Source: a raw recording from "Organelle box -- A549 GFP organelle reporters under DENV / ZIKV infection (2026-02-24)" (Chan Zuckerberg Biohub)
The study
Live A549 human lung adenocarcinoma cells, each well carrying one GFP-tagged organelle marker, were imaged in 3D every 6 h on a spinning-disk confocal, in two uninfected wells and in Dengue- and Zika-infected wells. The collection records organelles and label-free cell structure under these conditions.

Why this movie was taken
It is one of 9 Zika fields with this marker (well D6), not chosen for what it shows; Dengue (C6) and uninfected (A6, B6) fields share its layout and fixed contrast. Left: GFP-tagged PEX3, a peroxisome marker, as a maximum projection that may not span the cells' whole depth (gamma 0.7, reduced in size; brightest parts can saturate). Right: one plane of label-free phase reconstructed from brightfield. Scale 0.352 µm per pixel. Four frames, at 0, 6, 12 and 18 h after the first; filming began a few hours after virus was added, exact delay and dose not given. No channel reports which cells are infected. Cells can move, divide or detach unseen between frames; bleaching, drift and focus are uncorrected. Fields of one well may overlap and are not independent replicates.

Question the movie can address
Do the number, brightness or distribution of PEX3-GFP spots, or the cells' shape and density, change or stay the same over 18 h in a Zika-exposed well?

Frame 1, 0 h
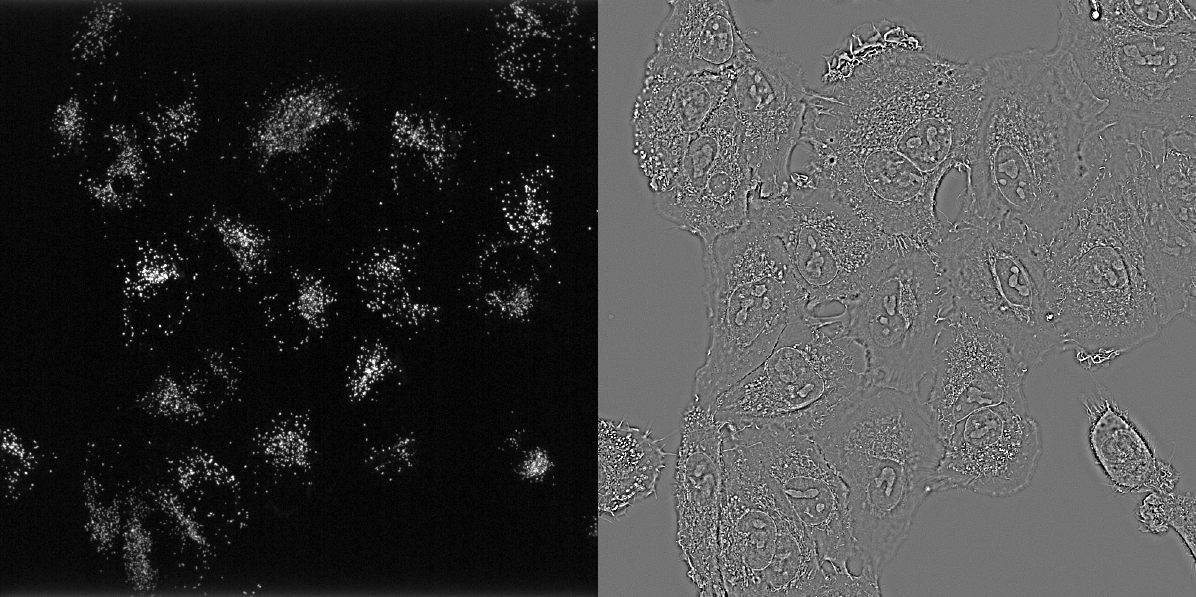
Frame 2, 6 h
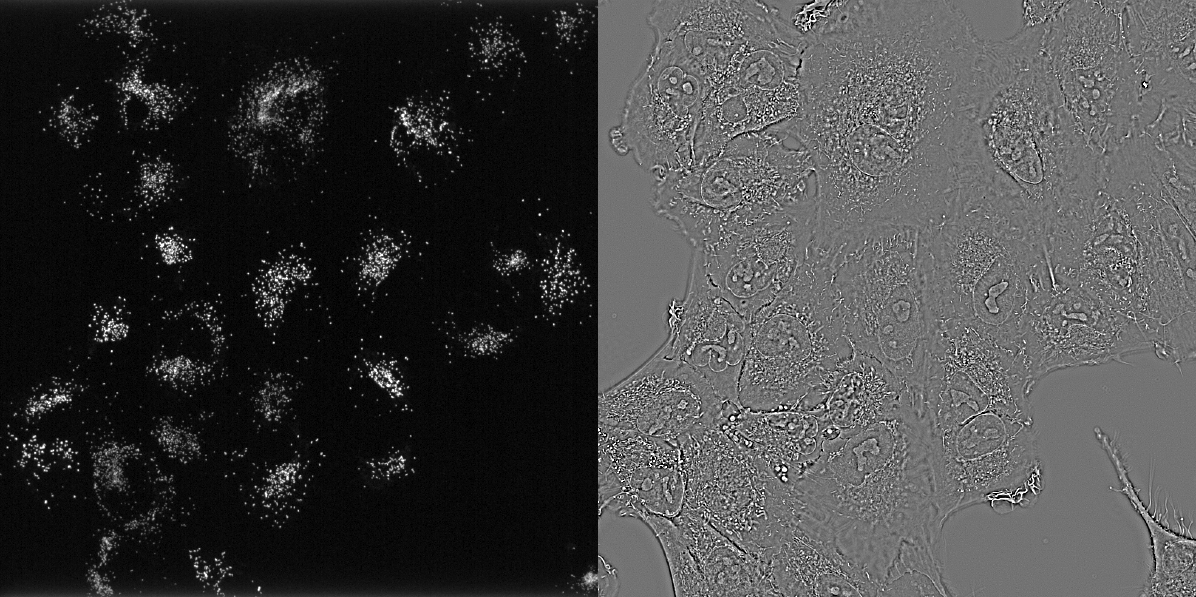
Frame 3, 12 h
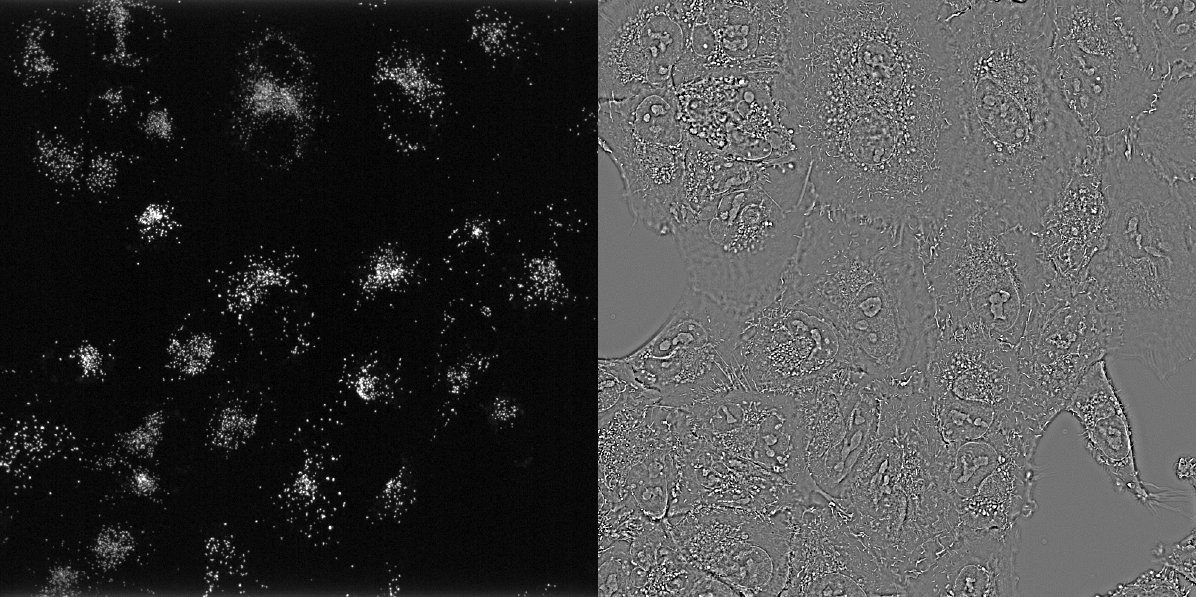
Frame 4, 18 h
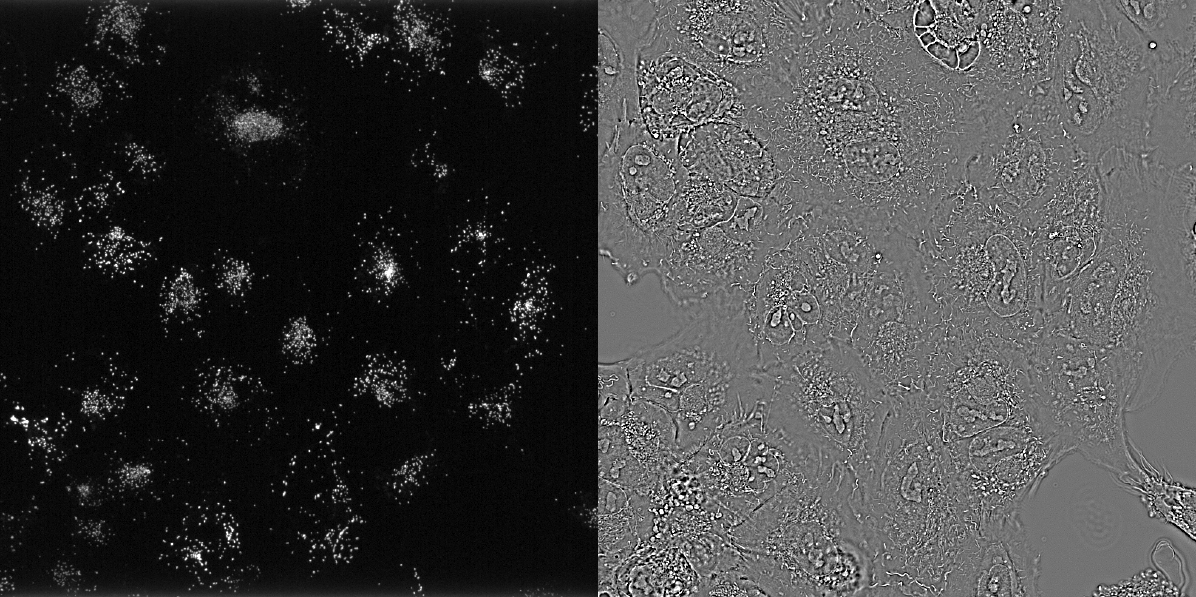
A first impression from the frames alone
Large, clear vacuoles fill a cell by 18 h while its peroxisomes persist between them. Seen: several clear, sharply bounded chambers of several micrometres press against one another in one cell at 18 h, and PEX3 spots lie between and beside them. Nothing comparable is visible at earlier times, though the cell may have entered from outside the field. Known: Zika has been reported to induce ER-derived vacuoles, but swollen endolysosomes or macropinosomes can look alike. The notes report similar chambers in another Zika field and nothing so extensive in three uninfected fields. Inference: this may be a late infected cell that has kept its peroxisomes, which would separate vacuolation from peroxisome loss.

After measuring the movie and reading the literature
Walled clear chambers beside one cell's peroxisomes
At 18 h one cell, cut by the edge of a Zika-exposed field, has a crescent of five clear walled chambers around a core that still holds peroxisome dots in ordinary numbers, but the movie cannot show that the cell is infected or that the chambers are inside it.

The tests that would decide this claim cannot be run: no infection marker, no ER, endosome or fluid marker, and no depth. The claim kept is therefore narrow.

Seen, in 1 cell and 1 of 4 frames: at 18 h a cell at the top edge of this Zika-exposed field has five clear chambers sharing thin bright walls. They measure about 4-11 µm along the long axis and are lighter in the phase image than neighbouring cytoplasm. They form a crescent over about 30% of the visible outline, so they do not fill the cell. It cannot be traced back: at 12 h the site is mostly flat cytoplasm.

PEX3 spots are present in the core and along the inner chamber walls. Eighteen of 102 lie over chambers against 30 expected (p = 0.004; clustered spots make this optimistic). Shifting the spots by up to 4 pixels gives 12-30, and depletion disappears at some shifts, so 'between the chambers' depends on unverified registration. The fluorescence is a projection and the phase one plane; the projection could place a neighbour's spots here. The number of spots is ordinary: 102 against a median of 85 in 21 windows of the same shape in this frame, and 84-92 in uninfected fields. That agrees with retained peroxisomes, but also with a cell that was never infected.

Link to Zika: clear chambers of some kind occur at 18 h in 3 of 3 Zika fields opened, 0 of 1 Dengue and 1 of 2 uninfected, the last fainter. The Zika fields share one well, the review was semi-blind, and six fields are too few to test. None of the six has a comparable cell at 12 h. My automatic detector showed no Zika excess, but it failed to isolate chambers and decides nothing.

Nature of the chambers: smooth convex outlines favour vacuoles; one-sided position, and the angular spaces between granular bodies and cell borders in ZIKV_7, favour pockets or blebs. I judge the two about equally likely.

Known work: the nearest paper opened, PMC6971992, summarises ER-derived vacuoles in Zika-infected cells; the original report could not be opened. Published peroxisome loss is partial, 60-70% at 48 h in astrocytes, so visible spots in one cell cannot separate vacuolation from peroxisome loss. The record holds no results. What remains new is one suggestive, edge-cut image.

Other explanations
1. Zika-induced ER-derived vacuoles, about 20% (within the vacuole half). For: seen in 3 of 3 Zika fields; published precedent. Against: a fainter form in 1 of 2 uninfected fields; one well; 1 to about 3 cells per field; no infection or ER marker; a crescent, not cytoplasm-wide.
2. Swollen endolysosomes, macropinosomes or other vacuoles unrelated to Zika, about 30%. For: clear and large, and the uninfected example. Against: no marker; nothing here separates it from rival 1.
3. Retraction pockets, intercellular clefts or blebs, about 45%. For: peripheral position, ZIKV_7's angular spaces, clear gaps in uninfected fields. Against: the main cell's rim is smooth and convex, and no retraction fibres are seen beyond it.
4. Reconstruction or focus artefact, under 5%. Against: thin matching septa without a series of halo rings. The filtered phase can exaggerate walls and light interiors.
5. Spots from a neighbour above or below. A bright granular neighbour adjoins on the right and the GFP is a projection, so this is possible for some spots; the cluster along the inner wall makes it less likely for all.

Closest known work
Nearest opened: PMC6971992 (review, passages read): extensive ER-derived vacuoles in Zika-infected cells by time-lapse and electron microscopy, ending in paraptosis-like death. Same: large clear chambers after Zika exposure. Differs: infection and ER origin were shown there; no peroxisome comparison in the passages read. Left as new: only the sight of PEX3 spots beside such chambers in one cell of unknown infection status.
PMC5470047 (Monel 2017, the original): tried, not in the open collection; known only through citing papers.
PMC9555206 (passages): 217 of 247 infected neural progenitors vacuole-positive. Different cells.
PMC7508361 (passages): vacuolation in infected myoblasts at 48 h.
PMC6678468 (passages): peroxisomes down 60-70% at 48 h in Zika-infected fetal astrocytes; PEX proteins lower from 24 h. Different cells, later than or near this movie's end.
PMC8874546 (passages): Zika capsid lowers peroxisome abundance in transfected A549.
PMC9431523 (passages): Zika-infected A549 impedance falls from about 24 hpi, with rounding.

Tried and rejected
Automatic enclosed-region segmentation recovered one chamber only. An automatic clear-region detector found part of the known cell but mainly picked up other structures, and at 18 h gave 20 regions in uninfected1_1, 1 in uninfected2_8 and 25 in Dengue against 18, 23 and 16 in the Zika fields: it shows no Zika excess, but fails as a chamber detector, so it is not evidence for or against. A first script failed on array size, rerun as a check. The shuffled 18 h tile review was semi-blind, by one reader who had already seen the fields. The spot-shift check weakened the depletion result. Not possible here: infection status, ER/endosome identity, depth, and whole-cell spot counts (cell cut by the edge). Three Zika, Dengue and uninfected fields and all other fields of the archive were left unopened (five-movie limit).

